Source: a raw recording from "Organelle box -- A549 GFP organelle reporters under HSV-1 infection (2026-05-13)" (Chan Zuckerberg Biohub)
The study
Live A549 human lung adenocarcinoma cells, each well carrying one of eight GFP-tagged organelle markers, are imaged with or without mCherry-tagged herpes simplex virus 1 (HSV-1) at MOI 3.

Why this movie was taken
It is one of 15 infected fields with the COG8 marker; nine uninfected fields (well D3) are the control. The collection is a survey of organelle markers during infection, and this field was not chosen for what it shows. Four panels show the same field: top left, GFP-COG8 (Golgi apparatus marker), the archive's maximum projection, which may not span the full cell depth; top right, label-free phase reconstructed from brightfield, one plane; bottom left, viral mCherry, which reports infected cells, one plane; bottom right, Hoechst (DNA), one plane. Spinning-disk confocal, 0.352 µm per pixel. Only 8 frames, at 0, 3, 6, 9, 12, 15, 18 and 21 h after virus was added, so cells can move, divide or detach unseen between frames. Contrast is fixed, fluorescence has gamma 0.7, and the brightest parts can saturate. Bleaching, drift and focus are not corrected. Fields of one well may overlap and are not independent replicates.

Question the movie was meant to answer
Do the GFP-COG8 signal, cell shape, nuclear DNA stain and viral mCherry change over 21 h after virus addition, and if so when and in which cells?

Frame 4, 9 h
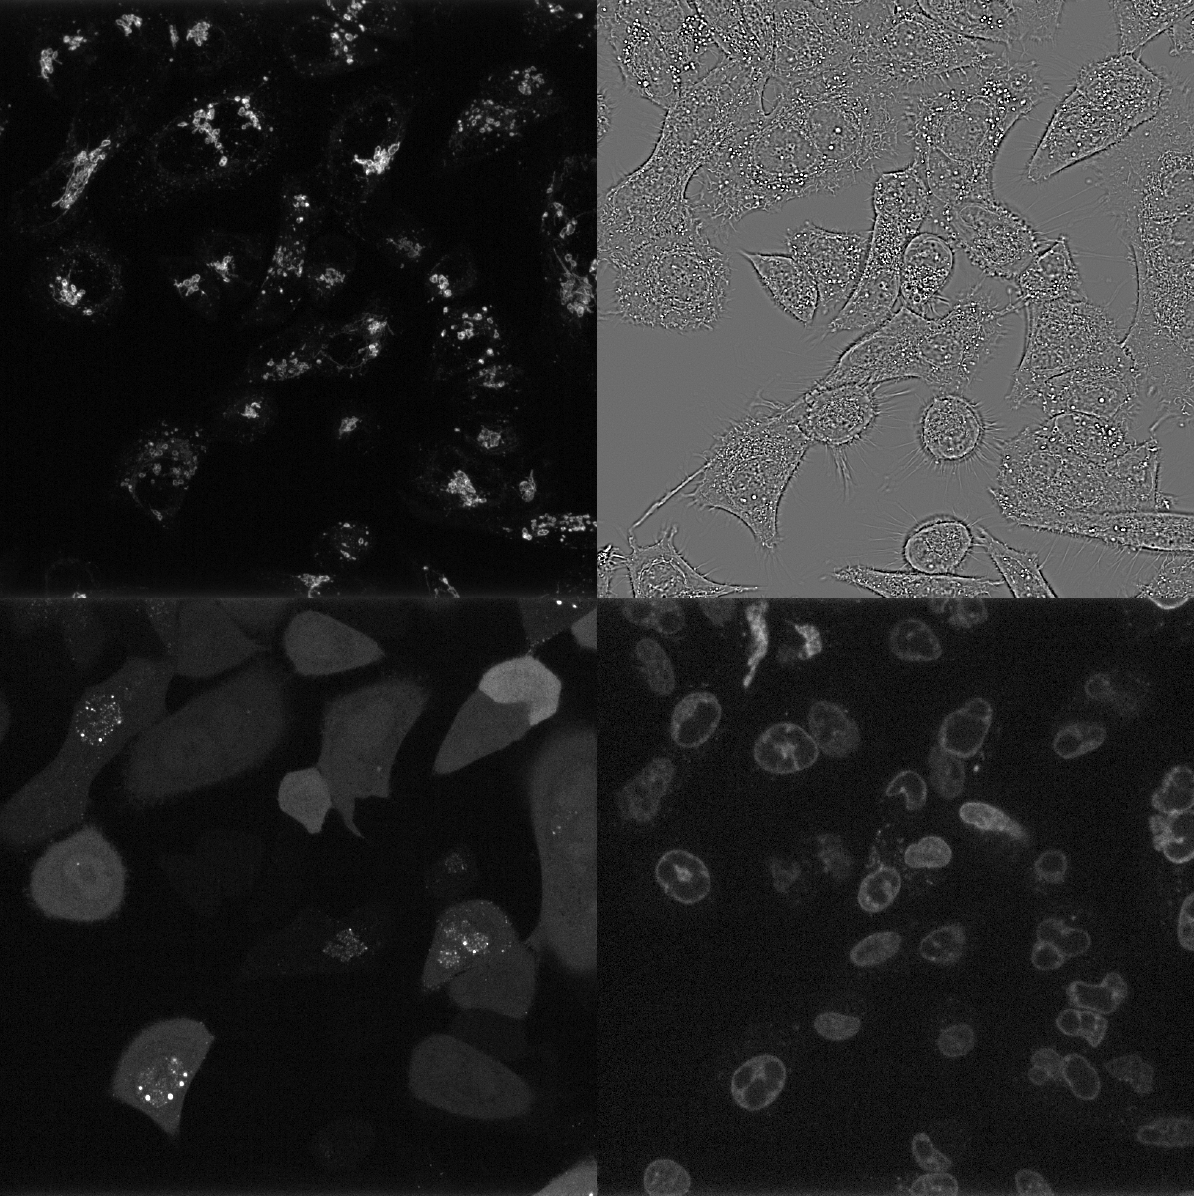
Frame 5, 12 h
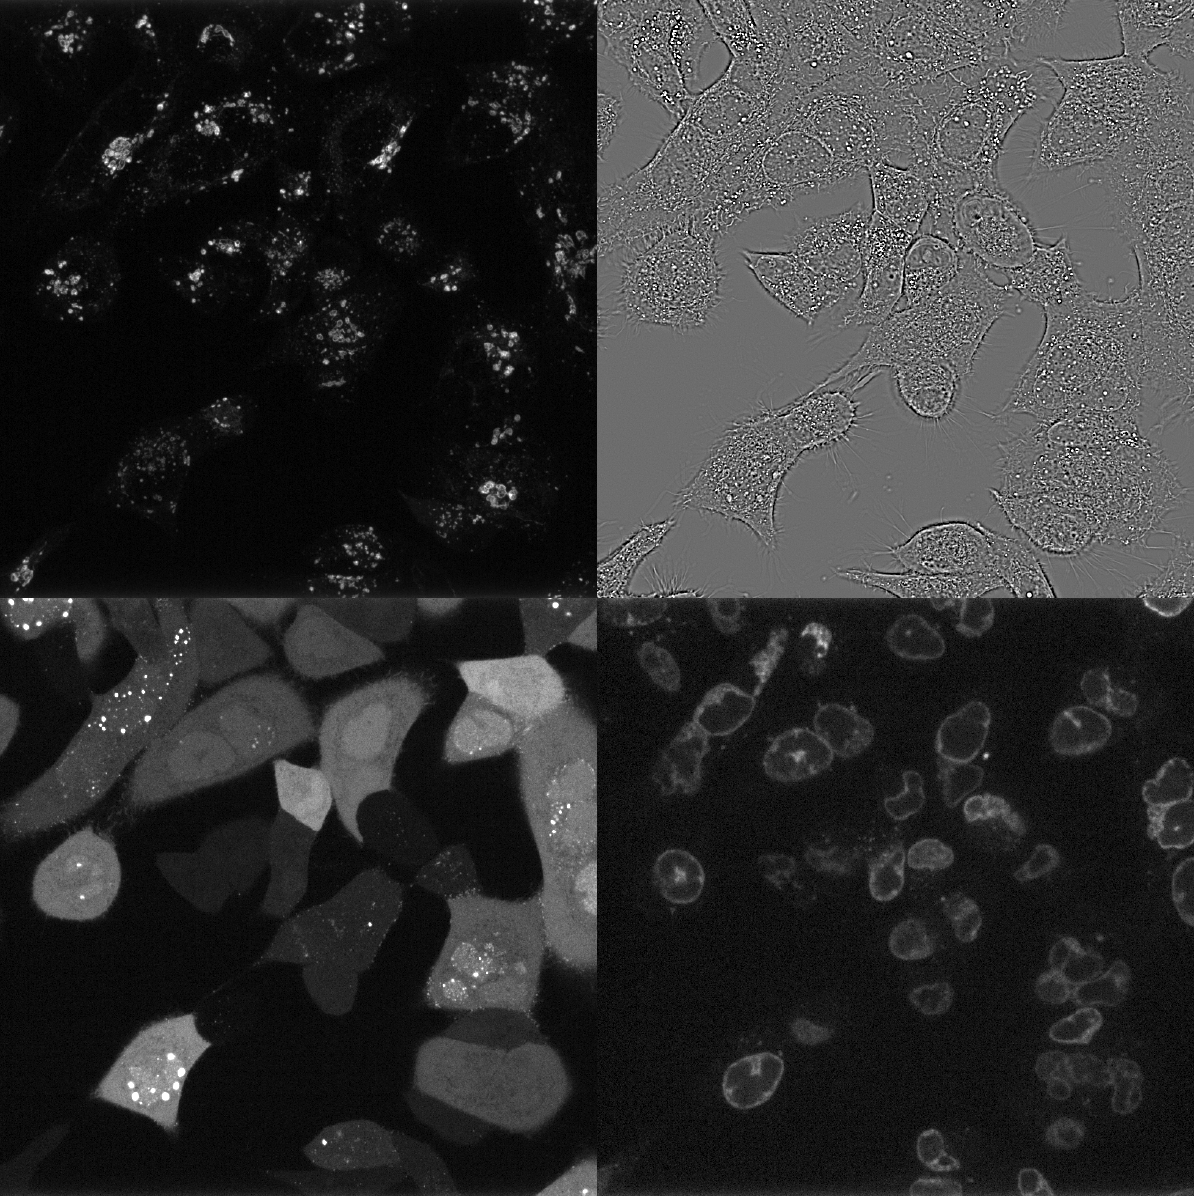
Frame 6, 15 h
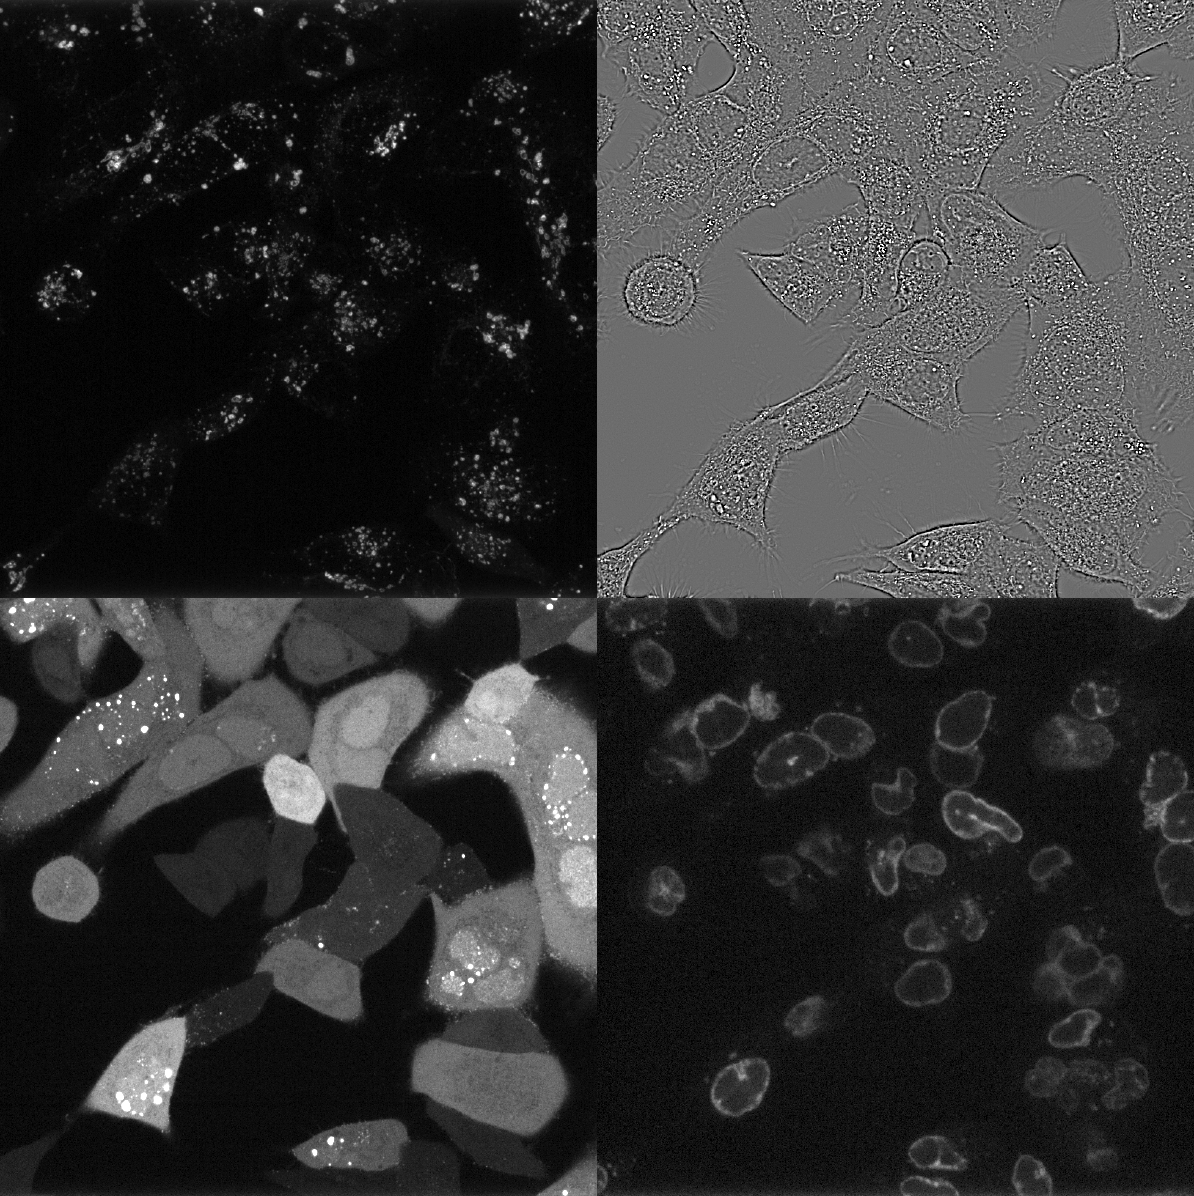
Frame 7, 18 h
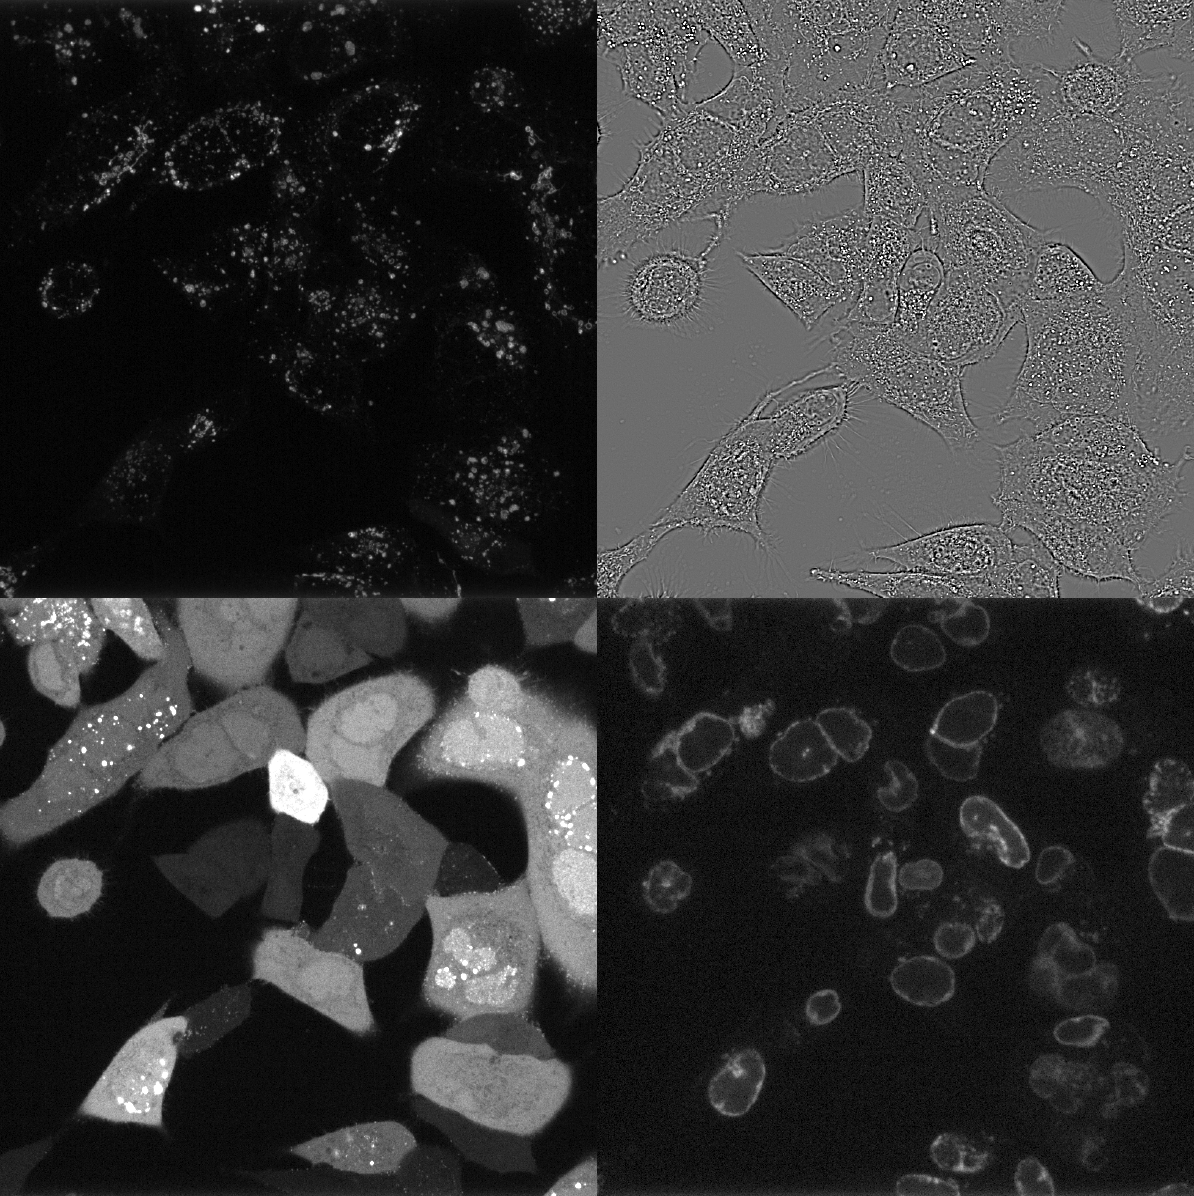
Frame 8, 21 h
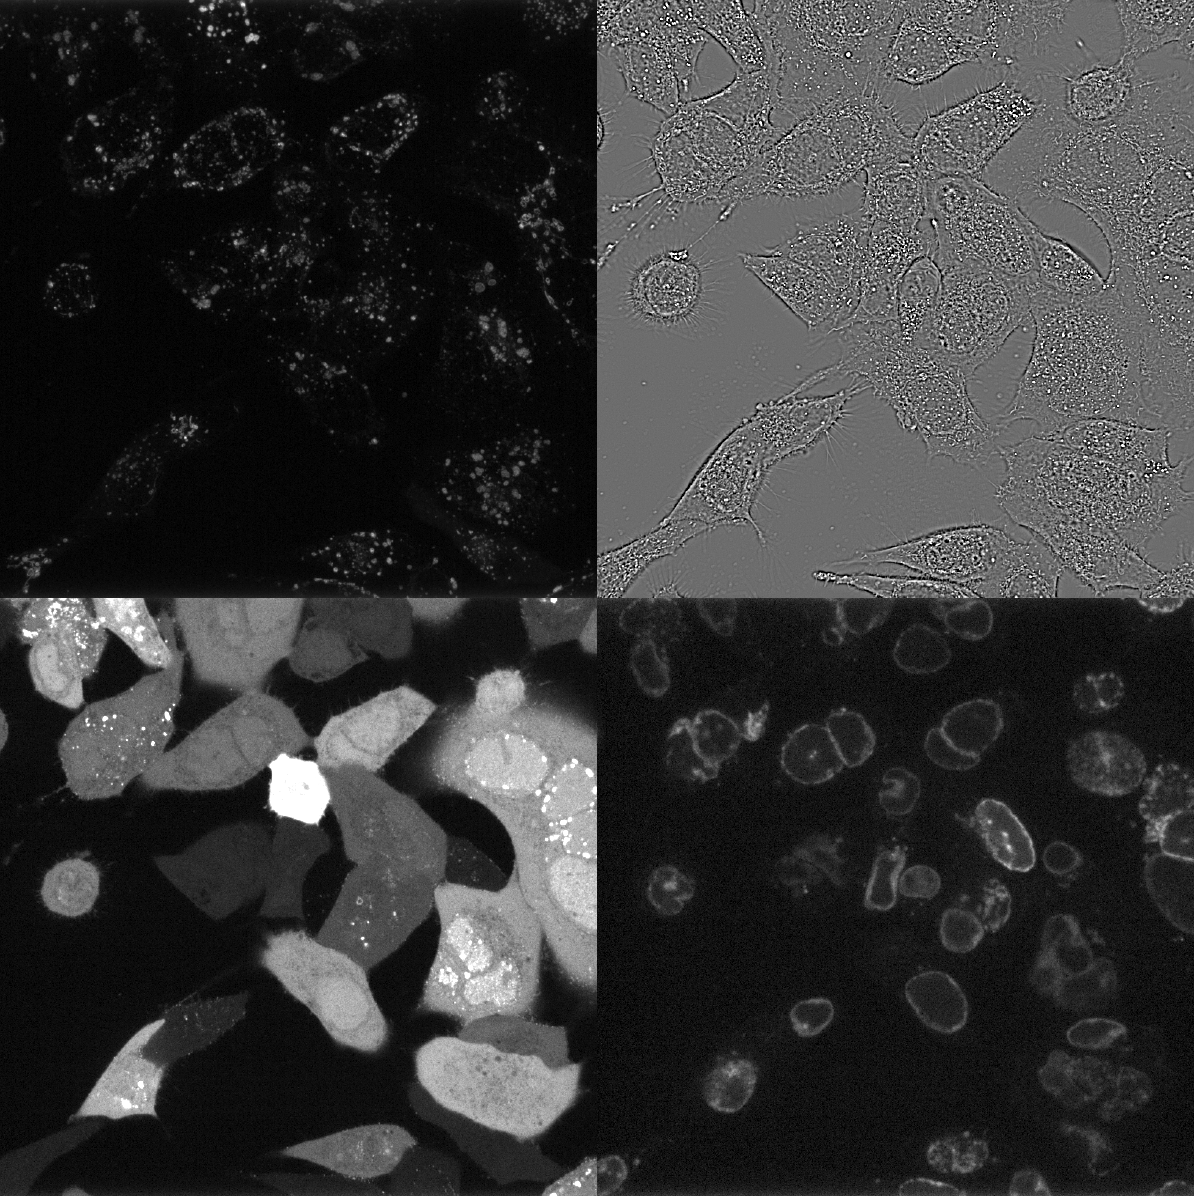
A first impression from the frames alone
Rounded cells stay dim, then viral expression climbs as they re-spread. Seen: the cell below the central cell is round and dim at 12 h, flatter and clearly brighter at 15 h, and among the brighter cells by 21 h, while the adjoining central cell changes far less. The dim cell above the central cell also spreads and brightens between 12 and 15 h. Inference: a rounded or poorly adherent state, or a cell-cycle state such as mitotic delay, may hold back viral expression, with release on spreading. Alternatively these are late second-round infections: the central cell shows puncta at its margin by 12 h, before the lower neighbour brightens. The two ideas predict different origins for the delay. Two cells only, and a round cell samples the single plane differently.

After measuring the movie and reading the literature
Rounded cells show herpes virus protein later
Nine hours after herpes virus was added, most rounded cells (16 of 21) had little of the virus's red protein, against 18 of 67 flat cells, but many rounded cells later lit up without flattening, so flattening is not shown to switch the virus on.

The tests that would settle the cause (dense z-stacks, shape manipulation, blocking of second-round infection) cannot be made here, and the ones that could be made mostly went against the proposed brake.

The first reader noticed two A549 cells that were compact and dim, then flattened and brightened with HSV-1 mCherry. Both are confirmed. The lower cell was flat at 6 h, round at 9 and 12 h and flat at 15 h; its linearised mCherry went 4.5, 50, 226, 408, 576 from 9 to 21 h. The upper went 2.9, 17, 78, 148, 228, and the central cell only 9 to 161. An in-focus nucleus and the size of the rise make a single-plane artefact unlikely.

The association is wider than two cells. At 9 h in four infected fields of one well, shuffled tiles scored from phase put 16 of 21 rounded cells, against 18 of 67 spread cells, at low mCherry (medians 5.8 and 56, P=2e-5). The direction held in four fields, significantly in three. Yet 5 of 21 round cells were already bright, and more than half of all dim cells (18 of 34) were spread. The one control field viewed had almost no round cells and no mCherry-filled cells.

Does spreading release expression? Of 25 hand-listed round cells, 13 re-spread by 15 h and 12 did not; 12 of 13 and 9 of 12 respectively gained reporter. Dim re-spreaders gained no more than dim spread cells (P=0.59), and 12-15 h gain did not depend on re-spreading (P=0.57). Both named cells rise nearly linearly from about 11 h, the lower one while still round. For the brake: cells round at 12 h had gained less from 9 to 12 h (P=0.013, uncorrected), and area at 9 h predicted mCherry at 12 h across all cells (rho 0.27), but not among dim cells (rho -0.15) nor from 6 to 9 h (rho 0.00). Some round cells stayed dark throughout.

Mitotic delay is not seen in either cell, though cell-cycle state was not measured. Second-round spread from the central cell is unlikely, since that cell was scarcely positive at 9 h, but it was not blocked.

The best reading, inferred, is staggered onset with rounding as a correlate. That rounding is caused by infection is untested, and the whole flat-round-flat course was followed in one cell. Onset spread of more than 3 h is published (PMC5671993), as is dependence on cell state (PMC5676043); a fixed-cell study reports rounder cells with higher expression (PMC10374626). What is left as new is a one-well association at 9 h, worth denser imaging but not a mechanism.

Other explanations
1. Roundness holds expression back until spreading (about 15%). For: the 17 cells still round at 12 h gained less over 9-12 h than the 8 re-spreaders (P=0.013), and 12 round dim cells that stayed round less than 10 spread dim cells (P=0.044; both uncorrected); across all linked cells, area at 9 h predicts mCherry at 12 h (rho 0.27, P=0.017, n=79), though bright cells were already brighter at 9 h. Against: 9 of 12 cells round throughout gained more than 20 units by 15 h (for example 14, 140, 300); 12-15 h gain does not differ between 5 re-spreading and 12 still-round cells (P=0.57); area at 6 h does not predict 9 h mCherry (rho 0.00, n=74) nor, in 20 dim cells, does 9 h area predict 12 h (rho -0.15; crude and underpowered).
2. Cell cycle or recent division (about 13%). For: a round, mitotic-looking cell at 6 h in the main movie may have become the dim pair that plateaus near 61 (link unproved); bridged daughter-like cells in C_3_13 start late. Against: no mitotic chromatin seen in A or B; division between frames is possible for others.
3. Second-round infection from the central cell (about 7%). For: onset near 11 h does not rule it out. Against: central is itself only 9 at 9 h; isolated round cells elsewhere also start late. Not tested by any block.
4. Single-plane sampling or cell thickness (about 5%). Against: A's nucleus is in the Hoechst slice; bright round cells are readily detected (left cell round from 15 h at 300-328; C_3_9 cell 5 at 153 at 9 h).

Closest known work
Nearest: PMC5676043 (passages opened), Drayman 2017: live single-cell HSV-1 reporter imaging; initiation predicted by cell cycle, velocity and local density; 70% of dividing cells show no further expression after mitosis. Same: cell state relates to reporter onset; roundness was a tested feature but not among the three retained. Differs: state at infection, MOI 0.5; no round-then-spread sequence in the passages read.
PMC5671993 (passages opened): mCherry HSV-1 onset varies by more than 3 h between cells at MOI 5. Same: staggered onset. Differs: no shape analysis in the passages read.
PMC6570482 (passages opened): variable ICP4 onset and rate; no shape link in passages read.
PMC10374626 (passages opened): HeLa mainly, also A549; simple state features explain little of HSV-1 expression; one HeLa subpopulation of smaller, rounder cells had HIGHER viral expression at 12 h. Opposite sign, fixed cells.
PMC6249643 (passages opened): HSV-1 CPE from 8-10 h in HeLa, label-free; cites early rounding and late flattening for vaccinia.
PMC5750403 (not opened, abstract only): commentary on Drayman.
Left as new: only the cross-sectional association of a round outline with low reporter at 9 h in A549, in one well.

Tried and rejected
Automatic area versus mCherry: weak at 9 h (cell 0.25, nucleus 0.21, n=97), stronger at 12 h (0.38, 0.33), absent at 6 h (-0.05) and 15 h (0.14). Forward: 6 to 9 h rho 0.00 (n=74) and -0.04 (54 dim); 9 to 12 h rho 0.27 (n=79, all) but -0.15 in the 20 dim cells. Watershed splits multinucleate and touching cells badly, and an uninfected field gave a spurious rho of -0.63 at 3 h (n=17), so small area correlations are not trusted either way. Integrated mCherry by region growing failed where cells touch. Hand lists were made after seeing mCherry; the shuffled rescoring reduces this bias but I had already seen the movies. Seven ambiguous cells were left out of the strict comparison; including them as round gives 28 cells, median 12.0 against 56.1, P=2.5e-5, with 9 of 28 bright. Subgroup P values are uncorrected and cells are not independent. Left cell rounds at 15 h after becoming bright and then plateaus (309, 328, 300): late rounding is a different event. Searches for rounding, re-spreading and micropatterns gave no direct match.

